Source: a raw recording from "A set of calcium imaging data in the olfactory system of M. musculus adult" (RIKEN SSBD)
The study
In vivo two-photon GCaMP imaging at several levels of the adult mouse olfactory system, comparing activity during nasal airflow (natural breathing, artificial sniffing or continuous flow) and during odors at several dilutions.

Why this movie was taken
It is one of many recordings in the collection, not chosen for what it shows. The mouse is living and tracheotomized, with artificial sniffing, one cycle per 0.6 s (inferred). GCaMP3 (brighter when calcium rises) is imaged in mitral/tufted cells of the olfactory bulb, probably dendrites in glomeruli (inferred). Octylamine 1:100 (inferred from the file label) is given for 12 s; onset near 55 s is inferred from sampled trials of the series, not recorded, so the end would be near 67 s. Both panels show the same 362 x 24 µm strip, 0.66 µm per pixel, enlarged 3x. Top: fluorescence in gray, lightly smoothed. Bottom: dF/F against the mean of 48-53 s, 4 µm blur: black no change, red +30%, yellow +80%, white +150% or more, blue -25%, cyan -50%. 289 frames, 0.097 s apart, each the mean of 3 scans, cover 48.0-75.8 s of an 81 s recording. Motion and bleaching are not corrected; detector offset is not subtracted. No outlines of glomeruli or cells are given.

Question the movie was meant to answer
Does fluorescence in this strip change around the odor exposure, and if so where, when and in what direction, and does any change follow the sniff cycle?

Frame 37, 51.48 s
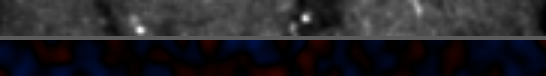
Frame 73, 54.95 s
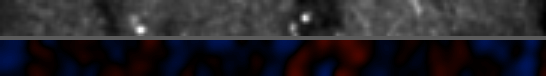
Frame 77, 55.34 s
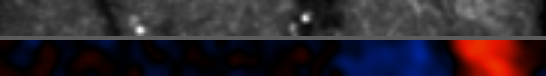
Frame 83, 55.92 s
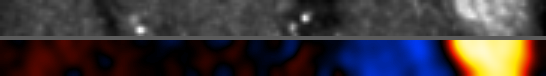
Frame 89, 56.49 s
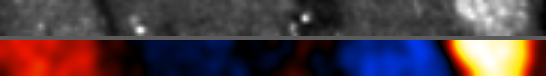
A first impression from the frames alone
One glomerulus goes from airflow-driven pulsing to suppression, then to prolonged sniff-locked excitation in one odor exposure. The same territory pulses about 5% with each sniff before odor. It drops 15-17% below reference and loses its rhythm from about 55.3 to 57.3 s, crosses reference near 58.2 s, reaches sniff peaks of about 90% near 62-63 s and still averages about 40% at 75.8 s. The reversal occurs while odor is presumably constant, so the sign of the response depends on time. Growth over about 4 s is too slow for simple rebound. Possible causes are early lateral inhibition overtaken by slow receptor recruitment, an odor that first blocks airflow-driven receptor activity and later activates it, or rising odor concentration in the mucus. GCaMP3 cannot separate lost input from inhibition.

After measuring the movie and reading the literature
Glomerulus silenced by odor, then strongly excited
In four of four trials in one mouse field, one odor-processing unit of the olfactory bulb dimmed and its breath-driven pulsing weakened or stopped for about two seconds when odor arrived, then it switched to strong, sniff-paced excitation that lasted to the end of the excerpt.

What could not be tested comes first. There are no blank trials, other dilutions, receptor recordings or ventilator trace, so the cause of what follows is open, and the data are four trials of one glomerulus in one field.

Clean air makes this glomerulus pulse about 3-5% every 0.6 s. With odor its level fell in 4 of 4 trials, by 7-15%; no equally long pre-odor stretch was as low. Its pulse became smaller than in any pre-odor window in 4 of 4, nearly vanishing in three and keeping about 40% in one. An added artificial pulse was recovered in all four. The level crossed baseline 2.5-3.3 s after the first glomerular response, reached 37-77% at 62-63 s and was still 36-45% at the end, with pulses larger than before odor, in 4 of 4. One trial (18) is weak: its fall barely passes the lowest single pre-odor frame and starts late.

Processing is unlikely to produce this. Three-scan averaging leaves about six samples per sniff. The 4 µm blur would spread the neighbour's brightness into this area, not darken it. The fixed baseline and unsubtracted offset rescale percentages but do not make opposite signs in turn; the gray panel agrees at r 0.999. Focus shift is small during the fall, though later drift may affect late values. The excerpt ends at 75.8 s, so recovery is unseen, and odor times are inferred.

The strip answers in a fixed order: a neighbour first and briefly, a distant glomerulus second and fading, this one last and longest. A slowly rising effective dose recruiting a weak channel would explain the late rise; it is an inference. The early fall begins soon after the neighbour's burst in three of four trials, which suggests local inhibition. Against that, the lowest point comes while the neighbour is still at 80-100% of its peak, and recovery can begin before it fades; published work finds such suppression usually mirrored in reduced glutamate input. Odor block in the nose remains about as likely. Rebound alone is too slow to fit. The first reader's list of causes is reasonable but undecided.

An apparent later sniff phase disappears with a 0.4 ms per 0.1 s change in assumed clock, so it is dropped.

The nearest paper opened, PMC11908152, shows suppression turning to excitation across concentrations in 10% of classified mitral/tufted glomeruli. What remains is a clean example inside one exposure, with weakened airflow pulsing. The likely source paper was unreadable and may plot it. I call it a new case of a known kind.

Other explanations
Shares are my judgement, for the main cause of the early fall.
1. Interglomerular inhibition, overtaken by growing input: about 40%. For and against as above.
2. Receptor-level block of airflow-driven or spontaneous activity, then activation: about 37%. For: mean and pulses fall together; fits PMC8059884. No direct evidence here; strong inhibition would look the same.
3. Valve or airflow change at onset: about 12%. For: pulses weaken. Against: late pulses are large. A brief flow change is not excluded without blanks or a flow trace.
4. Motion or focus: about 4%. Against: 4 of 4 repeats, 0.3 px or less in the suppressed period, 99% of pixels with both signs. Later drift (up to 1.9 px at landmarks) could alter late percentages.
5. Processing: about 2%. See full report.

For the late rise: rebound alone about 4%. Half-rise is 4.1-5.7 s after onset, and the signal is sustained to 75.8 s. Slow recruitment or rising dose is favoured, but lasting circuit excitation after odor is not excluded. Persistence past 67 s rests on an inferred offset; G2 steps up about 6-8% near 67 s in 4 of 4, while G3 shows no common fall there.

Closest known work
PMC11908152 (passages opened; preprint), nearest. Model and awake two-photon M/T imaging: 10% of classified glomeruli go from suppression to excitation as concentration rises (DI), 39% rise then fall (ID), explained by local and lateral inhibition and receptor affinity. Same: both kinds in one field. Differs: across separate concentrations; its model omits time; the passages read do not treat loss of airflow pulses.

PMC8059884 (passages opened): glutamate onto M/T tufts. Higher concentration gives adaptation in sensitive and slow growth in weak glomeruli; biphasic responses 3.5%; M/T suppression usually has matching glutamate suppression. It also states that M/T sequences of excitation and suppression across inhalations are known. Differs: exposures about 2-4 s; order of biphasic phases not established in what I read.

PMC8578712 (passages opened): M/T suppression persists under GABA-B block. No such reversal in the passages read.
PMC6597857 (passages opened): inhalation-linked suppression, dependent on baseline activity; single-inhalation averages.
PMC5890244 (passages opened): M/T response sign can flip across concentrations; spikes.
PMC4672005 (passages opened): responses over sniffs change as if odor were diluted, opposite to the rising dose inferred here.
PMC7378796 (passages opened): airflow locking.
PMC7335155 (passages opened): mixture antagonism in receptor neurons.
PMC3610170 (passages opened): no matching reversal in the passages read.

Left as new: one documented glomerulus in which fall, weakened airflow pulsing and later sniff-paced excitation occur in one exposure.

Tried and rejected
- Later sniff phase after odor: not supported; depends on an unrecorded clock.
- Release from G4 inhibition as the cause of recovery: came out against, since the trough falls while G4 is at 80-100%.
- My earlier '0-0.4 s' lag for the fall: wrong for file 18 (0.6 s in a check, 0.9 s).
- Blindness of the pulse measure: rejected. With the pre-odor pulse injected at its natural phase all four trials recover it (6.3, 6.9, 3.4, 5.2%). The low value for file 17 in a check (3.1%) was an opposed injection phase.
- G4 onset from a 3% threshold in files 17 and 19 (54.66 s): not used; in file 17 it was tripped by baseline noise. The 15% threshold is used.
- Correlations over trials (pulse size with depth r -0.85, depth with late level r -0.99): n=4, may reflect focus; not evidence.
- Dark gap beside G3 rises with no clear dip: unexplained, drift there; it does not share the fall.
- Not runnable: blanks, dilutions, receptor axons, blockers, ventilator trace.

